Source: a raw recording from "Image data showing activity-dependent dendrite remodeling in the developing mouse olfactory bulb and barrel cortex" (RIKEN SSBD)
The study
Two-photon calcium imaging of the mouse olfactory bulb in the first postnatal week, when mitral cells prune their primary dendrites to a single glomerulus. The collection includes living pups and acute slices, recordings without stimulus, and odour trials in a control pup and in pups whose sensory neurons express tetanus toxin light chain.

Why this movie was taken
It is one of the recordings without a stimulus, from an acute slice of a postnatal day 2 bulb perfused with artificial cerebrospinal fluid; a P6 slice is also in the set. Mitral/tufted cells, whose dendritic tufts fill the glomeruli, express the calcium sensor GCaMP3. No stimulus or drug is recorded. Left: fluorescence in grey, lightly smoothed, fixed contrast. Right: dF/F of the same field, black (0 or less) through purple and orange to pale yellow (0.5 or more), a proxy for calcium rises; baseline is a running 120 s median, so slow or sustained changes may be hidden. One plane, 509 x 509 µm; 600 frames, 0.430 s apart (the archive's interval), 0 to 258 s of a 301 s excerpt. No motion or bleaching correction: movement and focus drift also change both panels, and fine speckle is noise. No structure is labelled in the frames.

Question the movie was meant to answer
Without a stimulus, does calcium signal change in mitral/tufted cells of a P2 slice and, if so, where, when and how synchronously?

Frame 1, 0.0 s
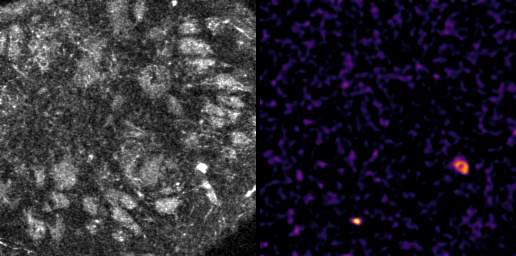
In this slice of a postnatal day 2 olfactory bulb, mitral and tufted cells are still choosing their wiring. Each begins with several dendrites and, over the first week, keeps one primary dendrite whose tuft fills a single glomerulus. There, sensory axons normally release glutamate, and tufts sharing a glomerulus also excite one another through glutamate spillover and gap junctions. Slicing severs the axons from the nose, so activity here must arise largely within the bulb or from cut terminals. GCaMP3 brightens as calcium enters during depolarisation and will show whether such activity occurs, and whether it is solitary or shared.

GCaMP3 fills ovoid patches roughly 30 to 70 µm across near the slice margin, too large for single mitral somata and probably tufts in immature glomeruli; fainter patches and fine processes lie deeper. Most are near baseline now, with only speckle in dF/F. Two small sites stand out: a compact spot about 10 µm across among the patches of the lower margin, perhaps one cell or dendrite segment, and a ring around a very bright, soma-sized body. That body's centre is already at the display maximum, so a calcium rise in it could register only at its rim; the ring need not mean movement. With no earlier frame, neither onset is known, and synchrony cannot yet be judged.

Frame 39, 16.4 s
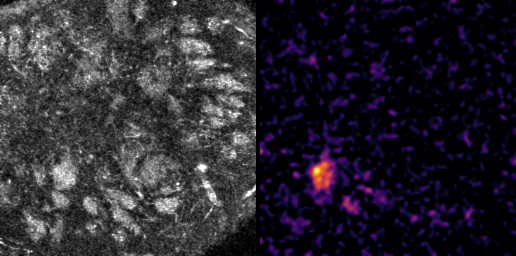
The mitral/tufted network is active without input from the nose, and its first large event passes from territory to territory. The core of a large rounded territory in the deeper lower bulb rises weakly at 4.3 to 4.7 s. The large lower-left tuft then saturates dF/F at 6.0 s, upper-left territories, an upper territory and right-margin tufts rise between 6.5 and 7.8 s, and the rounded territory rises again, more strongly, at 7.8 to 8.2 s. By 8.6 s nearly all of it is gone. Smaller events follow: the rounded core alone at 12.1 to 12.5 s, then the lower-left tuft, with weaker lower-margin tufts, from 15.5 to 16.4 s.

Filling of a whole tuft suggests that dendrites in one glomerulus are recruited together, probably by glutamate spillover and gap junctions. Lags of roughly half a second to a second between territories fit a slow wave rather than axonal conduction. In living pups of P1 to P2, spontaneous waves cross glomeruli, and drugs implicate glutamate released between dendrites (PMC11873734). The compact lower-margin spot fades and returns at 7.3 to 8.2 s, favouring a recurrent local transient. The ring fades over about 5 s while the tissue stays in register, favouring a slow calcium rise in that body.

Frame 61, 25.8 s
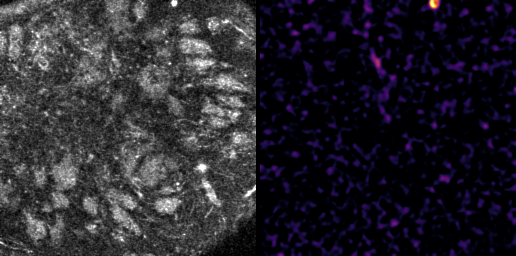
The mitral/tufted network falls silent after the tuft event, then a far larger calcium wave sweeps from the lower to the upper field in about 2 s. The lower-left tuft is back near baseline by 16.8 s, and only small sites signal until 22.8 s, when the rounded territory and that tuft rise modestly. By 23.3 s the lower-left tuft saturates dF/F; at 23.7 s it, the upper-left territories and an upper wedge-shaped territory are all strongly active, with the right-margin and lower-margin tufts weaker. At 24.1 s the upper territories dominate while the lower-left tuft falls, and at 24.5 s the excitation has reached the upper margin and left the lower field. It is gone by 25.4 s.

Continuous overlap between successive territories makes spread through excitatory coupling likelier than two unrelated bursts, although a shared drive with different delays would look similar. Diffusing glutamate or lateral dendrites could provide the link. Such patchy brightening in stable structures argues against focus drift as the main cause. A thin upper process, probably a dendrite, is slightly raised both before and after the wave, so it is not simply a remnant of it. A second very bright body, at the upper margin, also signals at 19.4 and 25.8 s, outside the wave's peak.

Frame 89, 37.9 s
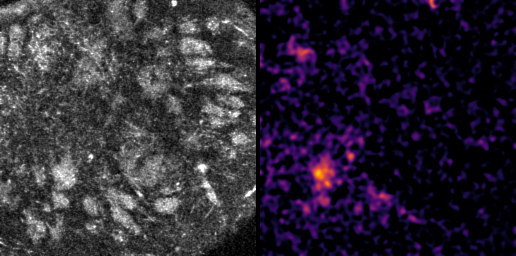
The network rests for about 10 s, then activity passes from the rounded territory to the lower-left tuft and onward. Between 25.4 and 35.7 s no whole tuft becomes strongly active; small sites do, with a weak patch at the left edge at 31.4 s. The bright, soma-sized body near the lower right margin rises at 27.6 to 28.0 s and declines over several seconds, the lower-margin spot rises at 29.3 s, and a punctum between the lower-left tuft and the rounded territory flares at 29.7 s and again at 34.5 to 35.3 s. These are probably single cells or dendrite segments.

The rounded core then saturates dF/F at 36.6 s and falls within half a second. At 37.5 s calcium rises across the large lower-left tuft and weakly in the lower-margin tufts, and by 37.9 s an upper-left territory joins. The order is therefore rounded core, lower-left tuft, upper-left field, over about 1.3 s. The tufts of the right margin barely join. Recruitment is partial, perhaps limited by patchy coupling or by which glomeruli have recovered. The diffuse halo around the lead tuft is probably fine dendrites or out-of-focus neuropil.

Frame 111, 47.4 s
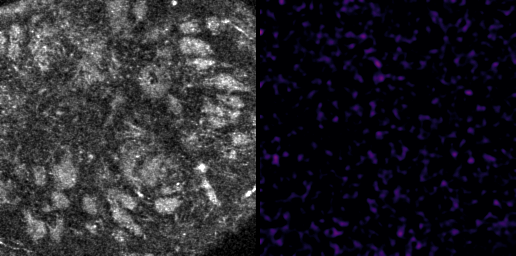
The rounded territory again rises before the lower-left tuft, and this time the wave goes on to fill the upper field. The previous event ends at the left edge of the upper field by 39.2 s, and the network rests until the rounded core rises at 43.1 to 43.9 s. At 44.4 s the lower-left tuft saturates dF/F, and at 44.8 s the upper-left arc and the upper wedge-shaped territory saturate in places, with right-margin tufts weaker. A wave this strong only about 7 s after the last argues against slow recovery limiting this tuft; greater local excitation may recruit more distant partners, through glutamate spillover or lateral connections.

A bent process roughly 100 µm long beside the right-hand lower-margin tuft also saturates at 44.8 s, at the height of the wave. It outlasts the tufts, staying strong at 45.7 s when only faint upper activity remains, then fades by 46.1 s. It is probably one cell's dendrite, recruited with the network but slower to recover. The punctum noted earlier flares as the wave ends, at 45.2 to 46.1 s, so single-element signals can lag the tuft-wide event. All is quiet at 47.4 s.

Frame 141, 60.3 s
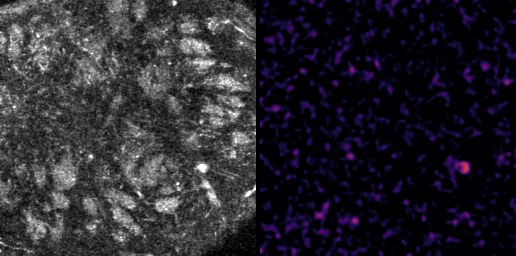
The network fires two events with different routes, so its spread is not fixed. The rounded core rises at 51.3 to 51.7 s, the lower-left tuft saturates dF/F at 52.5 s, and a tuft at the far lower-left margin follows at 53.0 to 53.4 s; the upper field hardly responds. At 58.1 s the second event starts in the opposite region, with a territory at the upper margin saturating and the rounded territory rising weakly. Upper-left territories dominate at 59.0 s, and the lower-left tuft reaches its peak last, at 59.4 s.

The order from upper to lower shows that the lower-left tuft can follow as well as lead. Spread along excitatory links from whichever territory fires first would explain both routes, though separate bursts remain possible in the second.

Between events the punctum beside the lower-left tuft flares at 53.0 to 53.8 s and the lower-margin spot at 55.6 to 56.0 s, supporting local activity. The bright lower-right body rises sharply at 58.1 to 58.6 s, about 31 s after its last rise, and is still raised at 60.3 s. Its neighbours do not brighten with it, so this looks like a slow calcium rise in that cell. The tufts are quiet by 60.3 s.

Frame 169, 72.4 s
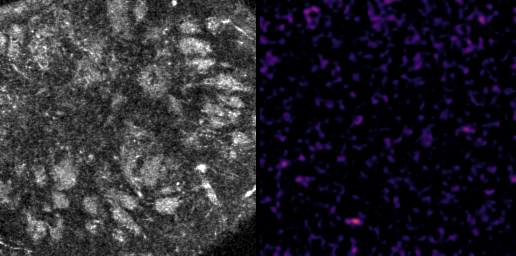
The network rests for about 7 s, then one long calcium wave visits most of the field over about 4 s. At 67.6 s the bent lower-margin process saturates dF/F while the rounded core rises weakly; at 68.1 s the core and the large lower-left tuft rise together, and at 68.5 s that tuft saturates. Excitation then moves to the upper-left territories at 68.9 to 69.8 s and the right-margin tufts at 70.2 s. The rounded territory and the upper wedge-shaped territory saturate at 70.6 s, and the upper-margin territory last, at 71.5 s. The field is dark by 72.4 s.

The rounded territory thus fires twice in one wave, weakly at the start and strongly about 2.5 s later, which suggests that excitation returns to it after passing through the upper field and that a weak first response leaves it excitable. A common drive with different delays remains possible. Each tuft falls within about a second, so inhibition or intrinsic repolarisation probably ends its burst locally while the wave continues elsewhere. The punctum beside the lower-left tuft flares at 60.7 to 61.6 s and the lower-margin spot at the end, supporting recurrent local activity.

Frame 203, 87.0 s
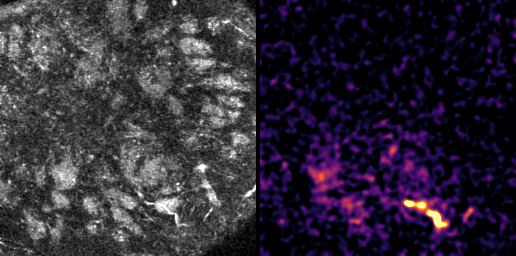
After the long wave the network fires mainly locally, then a single dendrite-like process becomes its most active element. A small site in the upper-left field, about 20 µm long, saturates dF/F at 72.8 to 73.6 s. At 78.8 s the large lower-left tuft saturates with small neighbours and lower-margin tufts, but without the upper field. A small structure at the left edge fires alone at 80.5 to 81.0 s.

A tiny punctum on the outer side of the lower-left tuft, distinct from the one beside the rounded territory, rises from about 74 s and stays raised past 84 s, its fluorescence almost doubling. This is one prolonged rise rather than repeated brief ones, consistent with slow calcium entry or clearance in a small soma or dendritic swelling.

The rounded core rises at 86.6 s, and at 87.0 s a bent process roughly 110 µm long, running along a lower-margin tuft and beyond it, saturates and stands out in raw fluorescence. The lower-left tuft and lower-margin tufts brighten only weakly so far, and the upper field is quiet. The process probably belongs to one strongly depolarised mitral or tufted cell. It fires after the rounded core has begun, so it could be driven by that territory.

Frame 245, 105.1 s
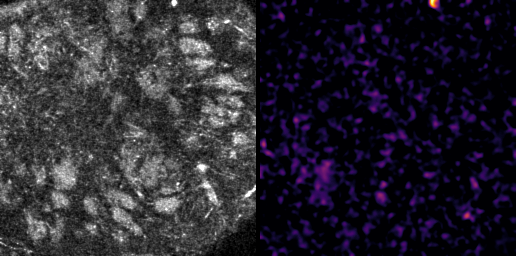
The event that began in the rounded core spreads widely, and a second full wave follows about 6 s later. By 87.9 s the large lower-left tuft and the upper-left arc saturate dF/F in places and right-margin tufts rise, while the bent process stays bright until 88.3 s. At 89.6 to 90.4 s only the punctum between the lower-left tuft and the rounded territory saturates, about 17 µm across, and the bright lower-right body rises again, about 31 s after its last rise.

The second wave starts in the rounded core at 93.5 to 93.9 s. A narrow band through the lower-left tuft follows at 95.2 to 95.6 s, a far lower-left marginal tuft at 96.0 s, the upper-left territory at 96.5 s, and the upper wedge-shaped territory with the rounded territory at 96.9 to 97.3 s. The field is dark by 98.6 s. Weak firing of the lower-left tuft did not stop the wave, so a given territory need not fire strongly to pass excitation on, or the spread runs partly outside the imaged plane.

After a rest, the lower-left tuft saturates at 104.2 to 104.7 s with lower-margin tufts and a weaker rounded core. The upper field hardly responds, and only the event's faint tail remains at 105.1 s.

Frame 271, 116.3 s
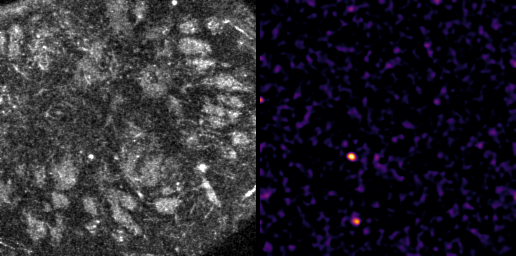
The mitral/tufted network rests for about 6 s, then a wave crosses the whole field in under 3 s and ends in the rounded territory. The lower-left tuft's tail is gone by 105.5 s, when a small upper-left site rises briefly. At 112.0 s that tuft rises with a faint rounded core, and at 112.4 s it dominates, with weaker lower-margin tufts. Upper-left territories and right-margin tufts follow at 112.8 s, and the upper wedge-shaped and upper-margin territories at 113.3 s. The rounded territory's core saturates dF/F last and most strongly, at 113.7 to 114.1 s. By 115.0 s all is dark.

The lower-left tuft has fallen before the rounded core peaks about 1.5 s later, although the two lie side by side. Excitation may therefore reach the core through the upper field, or the core may be slower to recruit after its faint early response; shared drive with different delays would also fit.

By 116.3 s all tufts are quiet, yet the punctum between the lower-left tuft and the rounded territory and the lower-margin spot are both raised, suggesting locally excited cells or dendrite segments that need no concurrent tuft event.

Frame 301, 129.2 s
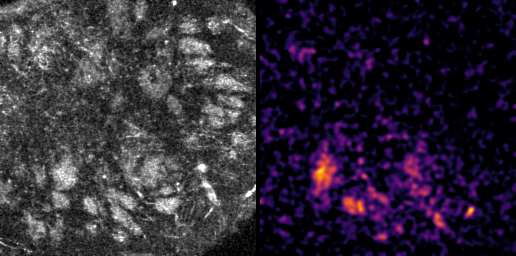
The mitral/tufted network sends activity along the left side of the field, bypassing its most frequent participant. The bent lower-margin process is weakly raised at 118.9 to 119.3 s, and the rounded core rises at 119.7 s. At 120.2 s a patch of neuropil at the left edge saturates dF/F, and at 121.9 to 122.3 s a second left-edge patch, roughly 110 µm further up, saturates too, with scattered signal reaching toward the upper-left territories by 122.7 s. The lower-left tuft stays quiet. If this is one travelling event, its pace along the edge is about 65 µm per second, far slower than axonal conduction and compatible with dendritic or spillover-mediated recruitment, perhaps partly outside the plane; separate bursts remain possible.

After about 6 s with only faint right-margin signal, the large lower-left tuft rises at 128.8 s together with the bent process. By 129.2 s lower-margin tufts and fine processes near the margin have joined, the rounded core more weakly, and upper-left activity is faint. Here the rounded core follows rather than precedes, so the usual order can change.

The bright lower-right body rises from 118.4 s, about 30 s after its last rise, supporting a slow rhythm of its own.

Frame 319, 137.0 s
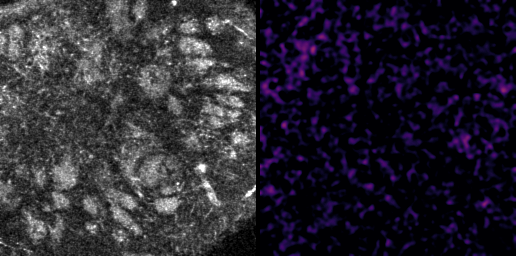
The mitral/tufted network completes one lower-to-upper wave, then starts another from the rounded territory. The lower-left tuft falls by 129.6 s while lower-margin spots and the rounded core are active. An upper-left territory saturates dF/F at 130.1 to 130.5 s, and the upper-margin territory ends the sequence at 131.4 s. The route thus takes about 2.5 s, too slow for direct axonal drive alone.

The tufts rest from 131.8 to 134.4 s. The rounded core rises at 134.8 to 135.2 s, and at 135.7 s the upper-margin and upper wedge-shaped territories are strongly active along with the rounded territory's flank and the lower-left tuft. At 136.1 s upper-left territories, a round territory beside the right-margin tufts and those tufts themselves join. Upper and lower fields are therefore active together, with the upper margin peaking slightly before the lower-left tuft, which argues against obligatory alternation and for more than one route out of the rounded territory. The diffuse rise between them is probably neuropil.

By 137.0 s only faint upper-left signal remains, so the excitation ends quickly. The bright upper-margin body signals at 133.1 to 134.4 s, when the tufts are silent, suggesting an independent source.

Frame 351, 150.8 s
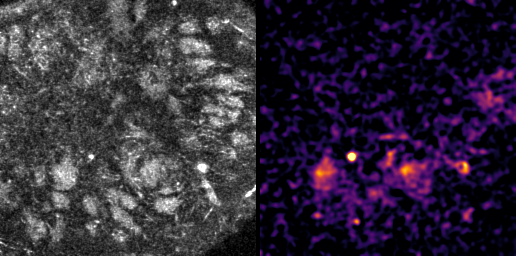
The mitral/tufted network drops to small local signals, then begins another shared event in the rounded territory. A faint, patchy calcium rise appears in neuropil below the upper-left territories at 141.7 s. The rounded core rises weakly at 143.0 s, a small tuft beyond the large lower-left one at 143.9 s, and the left edge at 144.3 s, while the lower-margin spot flares. This resembles a weak wave that fails to recruit the lower-left tuft or the upper field, so excitation can die out before spreading.

After about 5 s of quiet, a small site at the edge of the rounded territory rises at 150.3 s. At 150.8 s the rounded core and the large lower-left tuft rise together, with processes beside the core and weaker right-margin tufts; the upper-left field stays quiet so far. The punctum between the two leading territories saturates dF/F and stands out in raw fluorescence. It is a fixed site that has flared before, so a small soma or dendritic swelling with strong calcium entry is likelier than a drifting particle; it joins the tufts here but has also fired alone. The bright lower-right body rises again, about 31 s after its last rise, favouring slow calcium in that cell over movement.

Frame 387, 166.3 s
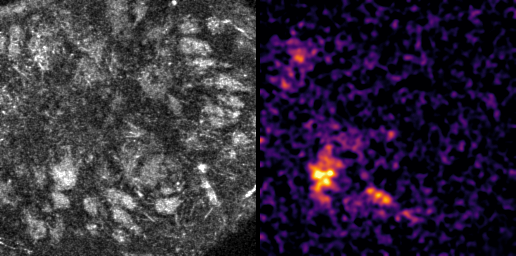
The event that began at 150.3 s grows into one of the broadest of the movie so far. By 151.6 s upper-left, upper and right-margin territories are active, and at 152.0 to 152.5 s the large lower-left tuft saturates dF/F throughout while the upper-left and upper wedge-shaped territories also saturate in places. The rounded territory, active at 150.8 s, has dropped out. All is nearly dark by 153.3 s. Upper and lower fields peaking together suggests strong mutual excitation, or a shared drive, rather than one-way transfer.

Weaker events follow. The rounded core rises weakly at 158.5 s and the lower-left tuft faintly at 159.4 s, and a tuft at the far lower-left margin saturates at 160.2 s while the upper field stays silent. At 161.5 to 162.3 s a patch about 35 µm across at the edge of the rounded territory fires alone, its fluorescence tripling. It is probably a small tuft or subcompartment that a few cells fill, active without its neighbours.

At 165.4 s the rounded core's edge rises, and at 166.3 s the lower-left tuft saturates at several points, with an elongated lower-margin tuft and, more weakly, upper-left territories. The rounded territory again leads by about a second.

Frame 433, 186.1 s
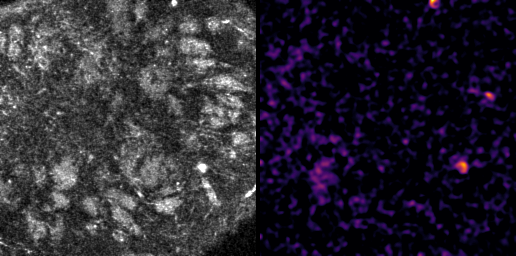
The mitral/tufted network alternates between single-element signals and a long wave that crosses nearly every territory. The previous event moves to the upper-left field, which saturates dF/F at 166.7 to 167.1 s. At 168.8 to 169.7 s the bent process beside the right-hand lower-margin tuft saturates while every tuft is quiet, so strong excitation of one cell need not recruit the network.

The rounded core rises at 174.9 s, the lower-left and right-margin tufts at 175.7 s, and at 176.2 s the lower-left tuft saturates throughout with upper-left territories active. The upper margin follows, and at 177.4 s the rounded territory and the upper wedge-shaped territory saturate, after the lower-left tuft has fallen. All is dark by 178.7 s. The rounded territory therefore both opens and closes the wave, as though excitation returned to it after its first weak response.

At 179.2 to 180.0 s only the punctum between the lower-left and rounded territories is active. The bent process fires again, more weakly, at 183.9 s. The lower-left tuft saturates at 185.2 to 185.6 s with lower-margin tufts but little upper response, and 186.1 s shows its tail. The lower-right body has risen again at about 182 s, on its roughly 31 s rhythm.

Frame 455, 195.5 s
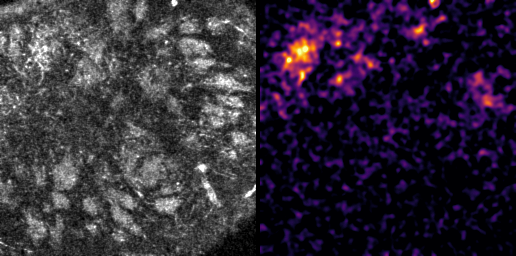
The mitral/tufted network falls back to rest, then another wave passes from the rounded territory through the lower-left tuft to the upper-left field. The tail of the lower-left burst is gone by 187 s, with a trace of right-margin signal. Only isolated signals follow: a faint trace of the bent process at 188.6 s, the lower-margin spot at 189.1 s and the slowly declining lower-right body.

At 193.4 s a site at the edge of the rounded territory saturates dF/F and the core rises, joined by the whole core at 193.8 s. The lower-left tuft rises moderately at 194.2 s as the core falls. At 194.7 s the signal is diffuse and the upper-left field begins to rise. By 195.1 to 195.5 s an upper-left territory about 300 µm from the core saturates, and its branching processes brighten in raw fluorescence; other upper territories and some right-margin tufts rise more weakly, and the lower field is dark.

The upper-left response far exceeds the lower-left one that precedes it, so its size is probably set by local regenerative excitation, such as glutamate spillover among its tufts, rather than by the strength of any trigger. A shared drive with different delays would also fit.

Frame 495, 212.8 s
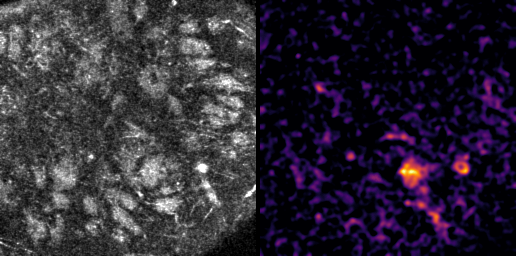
The wave closes in the rounded territory, and two weaker ones follow. At 196.0 s the upper-margin and upper wedge-shaped territories fire, and at 196.4 s the rounded territory saturates dF/F throughout, about 2.6 s after its first weaker rise; right-margin tufts last until 196.8 s. The field is dark by 198 s, so the same territory can start and end one event.

After about 6 s of rest, the lower-left tuft and the rounded core rise weakly at 203.7 s, and the tuft saturates and brightens in raw fluorescence at 204.2 s, with the left edge of the rounded territory and lower-margin tufts weaker. At 204.6 s the signal has moved to the left edge of the upper-left field, and at 205.0 to 205.4 s to its inner part, before ending. Progress along the upper-left field, rather than simultaneous firing, fits local spread between neighbouring tufts.

After another rest, the rounded core leads at 212.3 to 212.8 s, with a strip reaching the lower-margin tufts, while the lower-left tuft has yet to rise. A short process above the core is raised, probably a dendrite of a cell sharing its excitation, and the punctum joins weakly. The lower-right body rises at 211.9 s, again about 30 s after its last rise.

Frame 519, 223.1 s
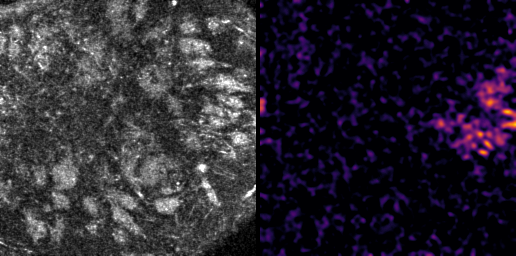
The rounded core twice fires first and the lower-left tuft next, but the excitation then goes to different regions. After the core's rise at 212.8 s, the lower-left tuft leads at 213.2 s, the upper-left arc at 214.1 s, and two spots in an inner upper-left territory saturate dF/F at 214.5 s. A tuft cut off by the left edge then rises at 215.8 to 216.2 s, followed by a marginal tuft at the far lower left that saturates at 216.6 to 217.1 s. This late activity could have travelled through tissue outside the field or begun there separately. A short process or spot beside the rounded territory is raised with it.

After quiet at 217.9 and 219.7 s, the core rises at 220.5 to 220.9 s, and the lower-left tuft saturates at 221.8 s. The upper-left field barely responds. Instead, the right-margin tufts and the neuropil beside them lead at 222.7 to 223.1 s, when both lower territories are dark. These tufts, often weak partners, can therefore be strongly recruited.

One opening sequence with changing followers fits flexible excitatory coupling, although independent bursts remain possible. The streaked signal at the right margin probably follows fine dendrites.

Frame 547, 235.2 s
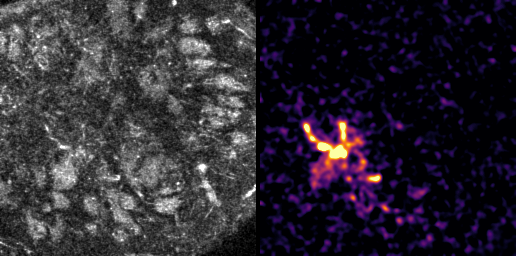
The mitral/tufted network rests until about 228 s, then makes another full lower-to-upper wave before one branched cell, or a few crossing dendrites, becomes its most active element. At 229.1 s the rounded core rises moderately with a saturating small site at its edge, and part of the round territory beside the right-margin tufts joins. The lower-left tuft saturates dF/F at 230.0 s with upper-left territories, which peak at 230.4 s alongside the far lower-left margin. Right-margin tufts follow weakly at 230.9 s, and an upper-margin territory saturates last, at 231.3 s.

After quiet until 234.3 s, two processes, each tens of micrometres long, saturate where they converge above the large lower-left tuft at 234.7 s, with little signal in the tuft itself. At 235.2 s they are still saturated and the tuft has begun to rise. The processes thus precede the tuft by about 0.4 s and could help drive it, although hidden input could excite both. They could belong to one mitral cell with several dendrites, as expected before pruning, but a soma is not resolved. A short, elongated spot between the lower-left and rounded territories saturates with them; it lies about 65 µm from the punctum described earlier and is a separate element, probably a dendrite segment.

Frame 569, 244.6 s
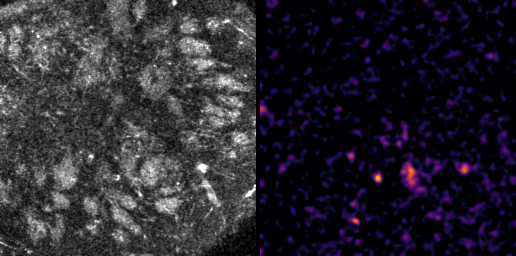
Excitation that began in the branched process fills the tissue around it and spreads, then a second wave runs from the rounded territory to the upper-left field. At 235.6 to 236.0 s the neuropil around the branches and the large lower-left tuft saturate dF/F; the signal reaches the upper-left field by 236.5 s and the upper wedge-shaped territory at 236.9 s, then nearly dies at 237.7 s.

At 238.2 s the left flank of the rounded territory and the upper wedge-shaped territory rise, and at 238.6 to 239.0 s both the rounded core and that upper territory saturate. Upper-left territories and neuropil near the left edge saturate at 239.5 to 239.9 s, while the lower-left tuft stays quiet. The upper-left field thus fires twice within about 3.5 s, and the second time without the lower-left tuft. Separate routes through patchy excitatory coupling with delays fit better than smooth diffusion; overlapping independent bursts remain possible.

The tufts are quiet by 240.8 s, but a short upper-left process remains raised, the punctum beside the lower-left tuft saturates at 241.6 s and fades over about 3 s, and the elongated spot stays raised. The lower-right body rises at 243.3 s, on its usual rhythm of about 31 s. At 244.6 s the rounded core rises weakly again.

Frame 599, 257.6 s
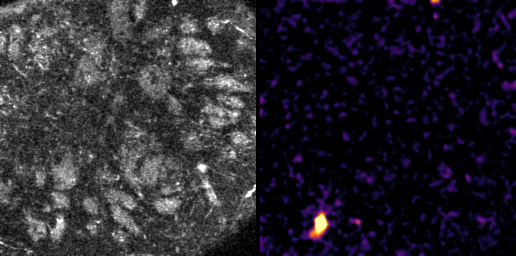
The mitral/tufted network ends the recording as it has behaved throughout, with single elements firing between brief, spreading tuft events. After the weak rounded rise at 244.6 s, the lower-left tuft and its neighbours rise moderately at 245.9 s without an upper response. The punctum beside that tuft is strong with it and again at 249.0 to 249.8 s, when both neighbouring territories are quiet, and the elongated spot stays raised for several seconds. These are probably local dendritic or single-cell signals.

The rounded core rises at 251.1 to 252.0 s. At 252.8 s a spot about 20 µm across saturates dF/F at the end of a faint process leading toward the lower-margin tufts, probably a soma or dendritic swelling. The lower-left tuft saturates only at 253.7 s, together with upper-left territories, which stay active at 254.1 s; right-margin tufts follow at 254.5 s. The spot thus precedes the main tuft rise by nearly a second and could be an early recruit. At 257.1 to 257.6 s a small far lower-left marginal tuft saturates almost alone, so strong local excitation need not spread.

Over the whole movie, this P2 slice shows spontaneous calcium rises that are often synchronous within territories and pass between them with delays, consistent with flexible intrabulbar coupling, whose mechanism imaging alone cannot identify.

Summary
Mitral and tufted cells in this P2 slice generate brief, recurrent calcium rises without any recorded stimulus. Cells or dendrites sharing a tuft territory usually rise together, probably through glutamate spillover and gap junctions, and many events then travel between territories. The large lower-left tuft fires 27 times, at a median interval of 9 s (5.6 to 16.4 s), each rise lasting about 0.8 s at half height. The rounded territory's core rises first in 20 of these events, by a median of 0.9 s. The upper-left field joins 19, after the lower-left tuft in 14, by 0.4 to 1.3 s. In seven, the rounded territory fires again 1.3 to 3 s after the lower-left tuft, often with the upper field (for example 70.6, 113.7, 177.4 and 196.4 s). Other events stay low (52.5, 104.2 and 185.2 s), start or peak early at the upper margin (58.1 s), or run without the lower-left tuft (119.7 to 122.7 s and 238.2 to 239.9 s). The broadest are at 23.7 and 152.5 s. A bent process, several puncta and a patch at the rounded territory's edge also fire alone, as at 90.0, 161.5 and 169.7 s. One bright lower-right cell body rises slowly about every 31 s.

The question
The movie answers it for this plane. Calcium signal clearly changes without a stimulus: whole tufts brighten in raw fluorescence and dF/F, while the tissue shows no measurable lateral shift and little change in sharpness. Rises occur across the slice, usually about 9 s apart. Synchrony is strong within many territories; between them it is delayed and partial, most often running rounded core, lower-left tuft, upper-left field, over about 1 to 2 s. Apparent spread is roughly 0.2 to 0.5 mm per second, limited by the 0.43 s frame interval. This fits the propagating waves reported at P1 to P2 and in the isolated bulb (PMC11873734). In the P6 slice of the same set, selected regions are nearly uncorrelated (mean 0.00, against 0.30 here), though this is one slice per age. The running baseline may hide slow changes.

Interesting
1. The waves follow a preferred but not fixed order, and the rounded territory often both opens and closes them. This could reflect slow excitatory spread that returns to its origin, or a shared drive with different delays. I am confident in the order and less so in its cause. Faster imaging of several planes, cutting between the fields, or blocking glutamate receptors would test it.

2. The lower-left tuft is the most regular participant but is usually not first, so it looks more like a relay than a pacemaker. It could also simply be well placed in the plane. Silencing the rounded territory and the lower-left tuft optically, in turn, would show which one starts the waves.

3. Single processes and spots fire apart from the tufts, strongly at 169.7 s, and sometimes just before them (234.7 and 252.8 s). They might be independently excited cells, perhaps with dendrites not yet committed to one glomerulus. I am confident that some activity is local; the developmental link is a guess. Sparse labelling with a calcium-insensitive red marker, patch recording and later imaging of the same cells in vivo would test it.

